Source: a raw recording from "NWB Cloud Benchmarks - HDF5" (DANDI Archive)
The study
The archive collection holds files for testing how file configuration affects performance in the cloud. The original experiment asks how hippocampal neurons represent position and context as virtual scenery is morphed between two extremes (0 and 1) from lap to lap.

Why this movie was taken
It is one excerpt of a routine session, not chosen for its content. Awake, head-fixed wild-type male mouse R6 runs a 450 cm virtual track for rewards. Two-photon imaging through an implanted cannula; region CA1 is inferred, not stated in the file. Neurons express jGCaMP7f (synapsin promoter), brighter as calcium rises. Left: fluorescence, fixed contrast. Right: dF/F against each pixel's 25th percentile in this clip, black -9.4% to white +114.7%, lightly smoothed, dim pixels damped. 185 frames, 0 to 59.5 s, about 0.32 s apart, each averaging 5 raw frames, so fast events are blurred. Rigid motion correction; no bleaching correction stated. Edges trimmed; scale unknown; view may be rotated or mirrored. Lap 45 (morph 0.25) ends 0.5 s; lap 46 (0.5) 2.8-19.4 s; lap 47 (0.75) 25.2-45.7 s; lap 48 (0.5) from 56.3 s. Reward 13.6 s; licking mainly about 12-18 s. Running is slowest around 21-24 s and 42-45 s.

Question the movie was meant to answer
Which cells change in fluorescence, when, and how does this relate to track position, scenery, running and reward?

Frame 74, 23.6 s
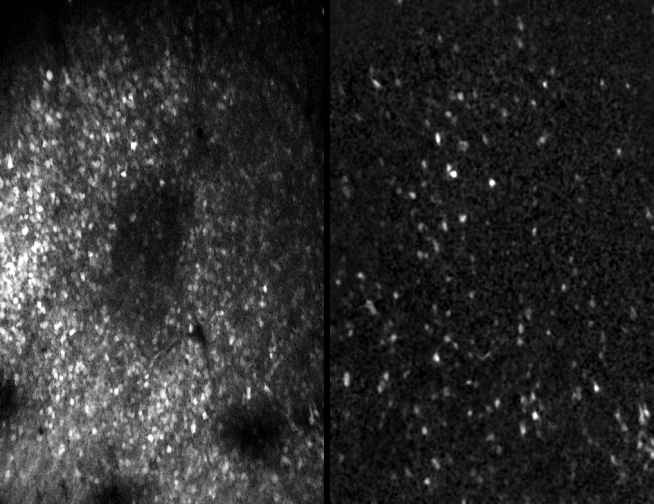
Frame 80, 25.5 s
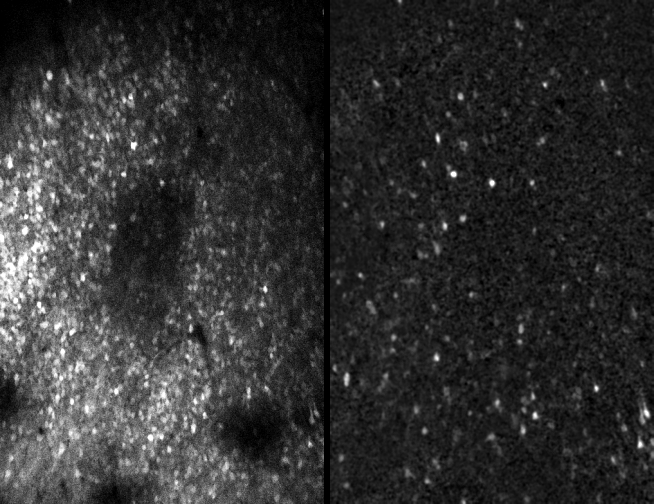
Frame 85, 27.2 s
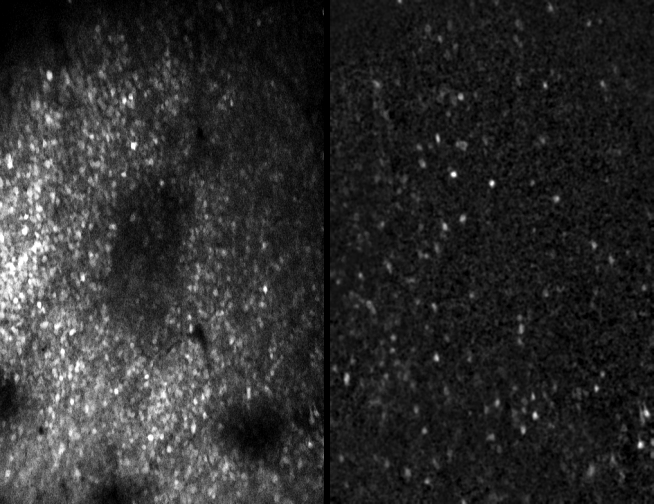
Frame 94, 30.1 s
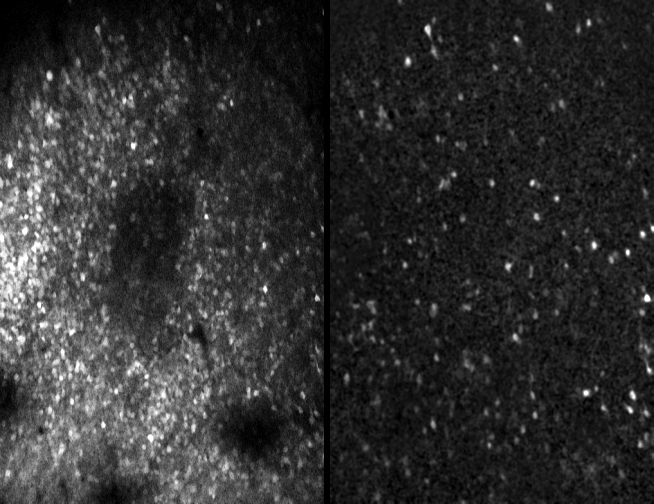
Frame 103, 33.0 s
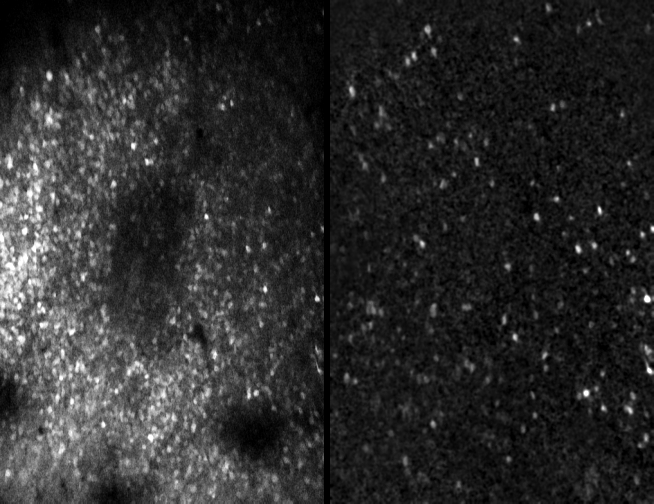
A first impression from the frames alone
One soma switches on about 3 s after lap end in two different gaps. Seen: what looks like the same soma lights around 22-23.6 s and stays visible to about 30 s. It builds again from about 48.8 s, is strong by 50.4 s and remains raised into lap 48. Lap ends were 19.4 and 45.7 s, so both onsets come roughly 3 s after leaving the track. The first onset is in the slowest running and the second during running, after different sceneries. The notes describe both events but do not link them. Around 3.5 s, the matching delay after lap 45, it is not clearly lit, but that gap lasted only 2.3 s and lap 46 had started. Inference: the cell may code time or state within the gap, with the signal cut off or reset by a new lap. A chance repeat among 658 sites remains possible.

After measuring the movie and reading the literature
Hippocampal cell lights soon after leaving the track
In a mouse running virtual laps, one hippocampal cell brightened about two seconds after the track ended in both long pauses but not in the single short one, and eight other cells also repeated their timing, though three pauses cannot show that the cell keeps time.

What cannot be tested comes first. Only three gaps are in the clip, one of them short, and there is no other movie, fine speed trace or screen record. Whether the cell codes time is therefore untested. The reader gave no coordinates; the cell studied is the best match.

The observation holds. A soma left of the lower dark patch (y=415, x=205) brightens in 2 of 2 long gaps and 0 of 1 short gap. It is one cell (centroids within about 0.2 pixels, change maps r=0.985), its surroundings do not brighten, and local image shift never exceeds 0.4 pixels. The detector puts onset 2.27 and 1.84 s after lap end; half-rise is 2.9 and 3.1 s, the reader's "3 s". The delay is not tight by every measure: first threshold crossing is 2.27 against 1.19 s.

The long glow is mostly decay. For any assumed decay of 6-10.7 s, estimated drive is low for 1.5 s, high until about 4-5 s, and weak (4-10, SE 4) later in the long gap. This argues against a constant off-track signal.

A small group behaves alike: 9 of 720 regions repeat their delay, against 1.0 in shuffles, at every setting tried. None of the 9 had a detected onset on the track between; 5 also rose in the short gap. Against this, only 24 of 88 regions active in gap 1 had any onset in gap 2, and delays across cells correlate weakly (rho 0.31, p 0.09). Three cells pair like this one where 0.44 are expected, yet at least one would arise by chance with probability 0.35. Shifting both reference times equally by up to about 3 s earlier works as well, so the anchor could be the track's end rather than the teleport itself.

Slow running alone does not explain both events. Distance run remains confounded with time. A related task begins the pause with a frozen grey screen, then a tunnel; if that applied here, the short gap held about one second of it, and no reset is needed (inference).

Processing is unlikely to have made the result: the raw panel shows it and clipped pixels were excluded from drive and half-rise. Averaging five frames limits timing to 0.32 s, the 25th-percentile baseline sets only the change panel, and the one-minute excerpt limits the count.

The nearest opened paper already describes CA1 activity extending into the teleport period (PMC12229899); the likely original paper could not be opened. What is new is one example cell, so interest is low.

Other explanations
1) Chance pairing of this cell, picked after the fact: about 20%; numbers in best_explanation. 2) Distance run since lap end: not excluded. From 3 s speed averages the detector onsets fall at roughly 50 cm in both gaps; using the earlier 1.19 s crossing gap 2 gives about 35 cm, so distance is no better fixed than time. 3) A simple timer or distance counter without the frozen-screen condition: the 2.3 s gap just reaches the usual onset delay and about 87 cm at 38 cm/s, yet there was no clear response; weak evidence against (1 gap). 4) Sustained off-track or grey-screen state: drive falls from 25-29 to 4-10 inside the long gap, against a constant signal; the residue is only 1-2.5 SE, so a graded one is possible. 5) Slow running: 5 cm/s near the first event, 29 then 17 cm/s near the second; against. 6) Reward or licking: reward in lap 46, none recorded in lap 47; time since reward differs; reward-relative position untested. 7) Scenery: gaps after morph 0.5 and 0.75 respond, the gap after 0.25 does not; a scenery effect is not excluded. 8) Approach to next lap: lap-start lag is 31.1 s against the cell's 25.9 s; against. 9) An anchor at the end of the track rather than the teleport itself: not excluded, because shifting both reference times up to about 3 s earlier by the same amount also gives 9-11 repeats. 10) Motion, neuropil or two cells: against, checks.

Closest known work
Nearest opened: PMC12229899 (Sosa, Plitt, Giocomo 2025; passages read). Same: laboratory, CA1 two-photon, jGCaMP7f under synapsin, virtual track with variable grey teleport period; it reports activity in that period, with reward-relative sequences extending sparsely into it and track-relative coding densest at track ends; the text cites Extended Data Fig. 5 for this (not viewable). Different: moving rewards, not morphing scenery; analysed by position; no single-cell delay after lap end in the passages read. PMC12140007 (passages read): CA1 time cells in a learned delay task. PMC10712950 (passages read): time versus distance cells in rats, the same ambiguity as here. PMC12712063 (passages read): CA1 time or distance ramping in mouse virtual reality with reward integration. Left as new: only one example cell, 2 events, with its delay after lap end.

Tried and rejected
Edge cell (412,316) as the target: responds in 3 of 3 gaps, which does not fit the reader's note for the short gap. Reset by the new lap: not needed, and not tested. Blip at frames 9-10: not accepted, frames 1 and 3 are as high. Ordered delay sequence across cells: not shown, rho=0.31, p=0.09, 30 ROIs; of those, 11 of 30 agreed within 0.5 s, against 0-2 in five control window pairs holding only 3-11 ROIs each. Firing through the whole long gap: suggested by the slower decline (0.056/s against 0.13/s) but drive there is only 4-10 with SE 4. Exact lock to the moment of lap end: not shown, see rival 9.

